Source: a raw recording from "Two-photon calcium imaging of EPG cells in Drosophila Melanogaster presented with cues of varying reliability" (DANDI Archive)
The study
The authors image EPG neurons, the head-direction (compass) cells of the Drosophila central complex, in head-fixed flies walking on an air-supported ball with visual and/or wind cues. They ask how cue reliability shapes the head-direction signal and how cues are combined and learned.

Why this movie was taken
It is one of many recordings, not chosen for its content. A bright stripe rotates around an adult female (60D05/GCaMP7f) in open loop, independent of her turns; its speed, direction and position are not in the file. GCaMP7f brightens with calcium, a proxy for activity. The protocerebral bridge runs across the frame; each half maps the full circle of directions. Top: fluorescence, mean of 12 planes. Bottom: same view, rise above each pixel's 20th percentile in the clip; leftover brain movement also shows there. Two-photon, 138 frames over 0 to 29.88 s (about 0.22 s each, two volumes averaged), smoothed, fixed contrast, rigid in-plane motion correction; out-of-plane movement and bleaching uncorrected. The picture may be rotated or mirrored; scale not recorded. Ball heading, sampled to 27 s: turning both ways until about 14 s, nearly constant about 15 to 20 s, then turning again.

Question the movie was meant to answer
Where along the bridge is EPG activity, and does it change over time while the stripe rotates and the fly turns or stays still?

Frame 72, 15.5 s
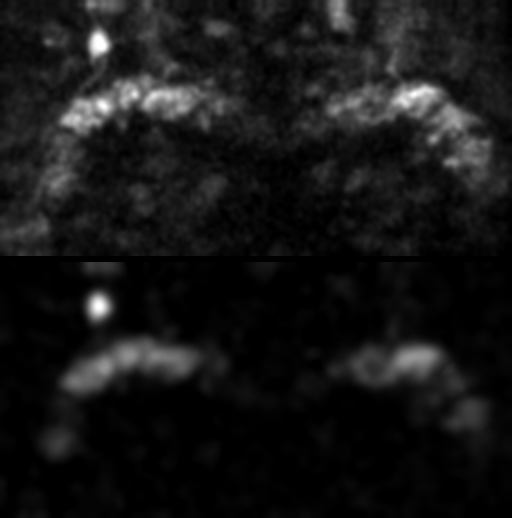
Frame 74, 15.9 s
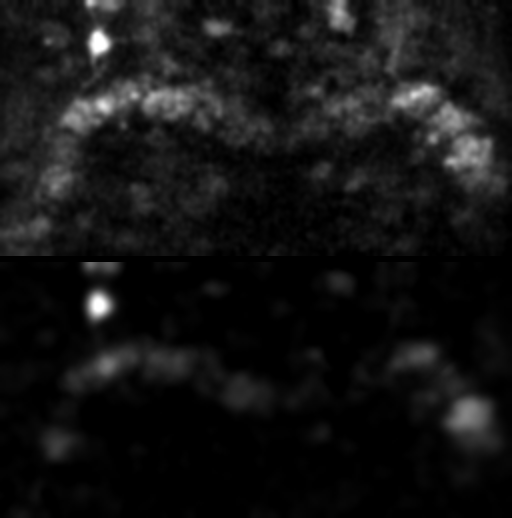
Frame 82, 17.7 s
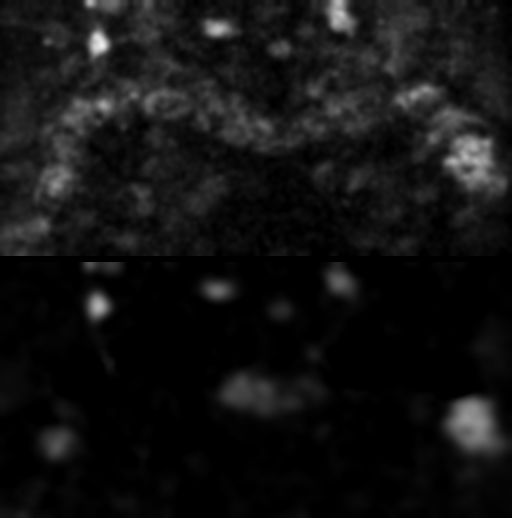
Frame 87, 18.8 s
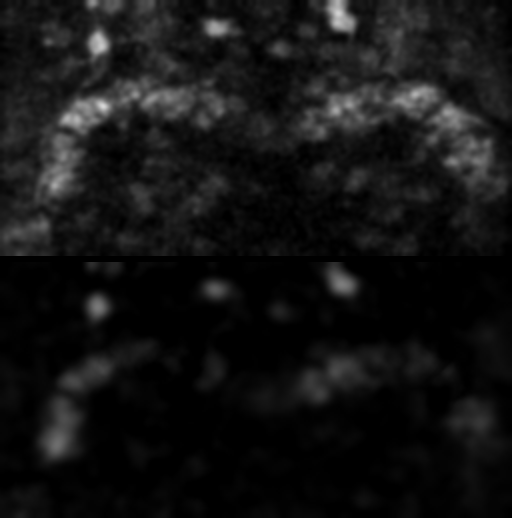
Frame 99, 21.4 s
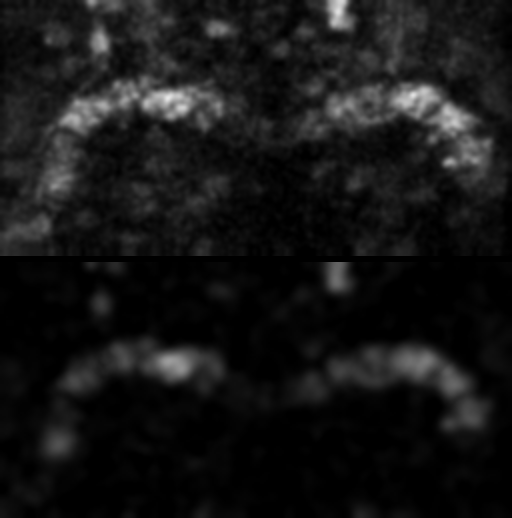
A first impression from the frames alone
The two bridge copies briefly disagree about heading. Seen: at 15.9 to 16.1 s the second half already peaks at its lateral glomerulus while most of the first half's activity is still mid-bridge, with only a weak medial patch. At 22.0 s the second half is strong out to its lateral end while the first half peaks in the inner mid-bridge with a weak medial shoulder. By 22.9 s the first half's peak has not moved, but the second half's has returned to its outer mid-bridge. Established: left- and right-projecting EPG cells are different neurons sharing one ring. Inference: the two populations could be driven or inhibited unequally, so one copy leads for under a second. Unequal glomerular gain is the main rival explanation.

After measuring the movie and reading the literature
Two compass copies mostly agree while direction jumps
The two copies of this fly's internal compass stay matched in nearly all frames, and the one lasting mismatch, about 1.5 s long, falls where the signal fades at one direction and regrows on the far side, so that both copies are weak and double-peaked and their computed direction is unreliable.

Compass cells (EPG neurons) send two copies of one heading signal to the fly's protocerebral bridge. The first reader saw the copies disagree near 16 s and 22 s and proposed unequal drive.

What the claim needs, and what could not be run: simultaneous ellipsoid-body imaging, single planes and stripe position are not in the files. So cause and spiking are untested.

I traced the bridge, found eight glomeruli per half, and scaled each to its own range using two recordings of this fly. When the bump is clear, the halves keep a constant 23-degree offset to within 2-3 degrees. 

The 22.0 s case, one of the two, disappears. After scaling, both halves have the same broad profile, and one predicts the other better than in most frames.

The 16 s case remains in the measured signal: 47-99 degrees at 15.7-16.4 s, more than ordinary residuals give. But the bump is then in transit. The fly is still, the old bump fades and a new one grows almost opposite, so each half holds two weak, opposed peaks. I asked what would happen if both halves obeyed one shared old/new mixture. The model alone produces differences of 29, 152, 71 and 34 degrees, against 59, 98, 66 and 46 observed, and separate mixtures fit scarcely better. Across 13 detected jumps in three movies, the new-bump share of the halves differs by at most 0.08 on average in 10; the three exceptions are fast sweeps in one fly, where the two-state model is poor.

Several measurements go against this reading. Weakness alone does not cause mismatch: only 4 of 68 other weak frames exceed 45 degrees, while 7 of 7 do here. At 16.1-16.4 s the second half shows a larger share of the new bump. Predicting one half from the other, with ordinary errors, typically gives about 12 degrees. The shared-mixture model takes its end profiles from this same epoch, so lasting brightness differences, such as an over-bright L3 glomerulus present before the jump, are built in. It explains the angle without explaining that brightness. Averaging 12 planes could also produce part of it through depth movement.

No lasting mismatch was found in the three other movies measured; an apparent one came from a single phase method and is withdrawn.

I conclude, at about 80%, that in this event the copies jump together and the disagreement is a readout effect. A real lead by one half stays possible at about 10%. The nearest opened paper found no turn-dependent left-right difference in EPG bridge activity; the passages read in the source paper contain no left-right comparison.

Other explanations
1. Unequal static glomerular gain: about 95% for 22.0 s. Not enough at 16 s, where the difference survives normalisation.
2. Slow fluorescence in one L3 cell or neurite: a contributor. Replacing L3 by its prediction cuts frame 74 from 99 to 33 deg, but frames 73, 75, 76 only to 45, 43, 34. Against: masking the visible spot gives only 101 to 85; slow-lag terms leave 74-83; outside this epoch the L3 residual does not follow L3's own lag (r 0.01). Replacing L3 and L6-8 leaves 3-14 deg, but this is partly circular since predictions come from the other half.
3. Left and right EPG cells truly driven unequally, second half leading: about 10%. For: R7 at .80-1.05 of its new level while L7 is .44-.69 at frames 73-75, and the frame 75-76 shares. Against: shared onset and near-equal fits; R7 lies between L6 and L7; one event.
4. Turning-related input: under 5%. Ball moves 0-1 deg/s at 16-20 s; fast turns elsewhere show 1-16 deg, 24 in the one-second bin starting at 15 s when the fly is still.
5. Out-of-plane motion: 5-10%; cannot be tested in plane-averaged frames.

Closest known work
Nearest: PMC5440168 (opened, passages). Same: EPG imaged in both bridge halves, two bumps; no difference in EPG activity for ipsilateral versus contralateral turns at any velocity. Differs: averaged by turn speed and registered to the right-half EPG bump; no frame-by-frame left-right phase or jumps in the passages read.
PMC12321575 (source, opened): same data type, one position per time point.
PMC10881393 (opened, one passage): two copies of the bump in the bridge track heading.
PMC5306390, PMC5529380, PMC9286743, PMC9729112: search results only, not opened.
From memory, untested: bumps jumping by fade and regrowth under abrupt visual change.
Left as new: only the per-frame check that the halves jump together, on few flies; no new biology shown.

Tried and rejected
Raw brightness as phase (glomeruli differ about threefold). Two crashed scripts, rerun. Nearest-neighbour revisits: second-half correlation 0.87 at 22.0 s, but -0.31 at 15.9 s with no close match. PCA phase: same main-movie result plus 33 deg at frame 108, but disagreed with glomerular phase in rec_15982105 and rec_15982051 (at most 21 deg by PCA, 68 by glomeruli); glomerular values kept. Constant lag between halves: best at zero frames. Spot mask and slow-lag regressors: partial effect only.

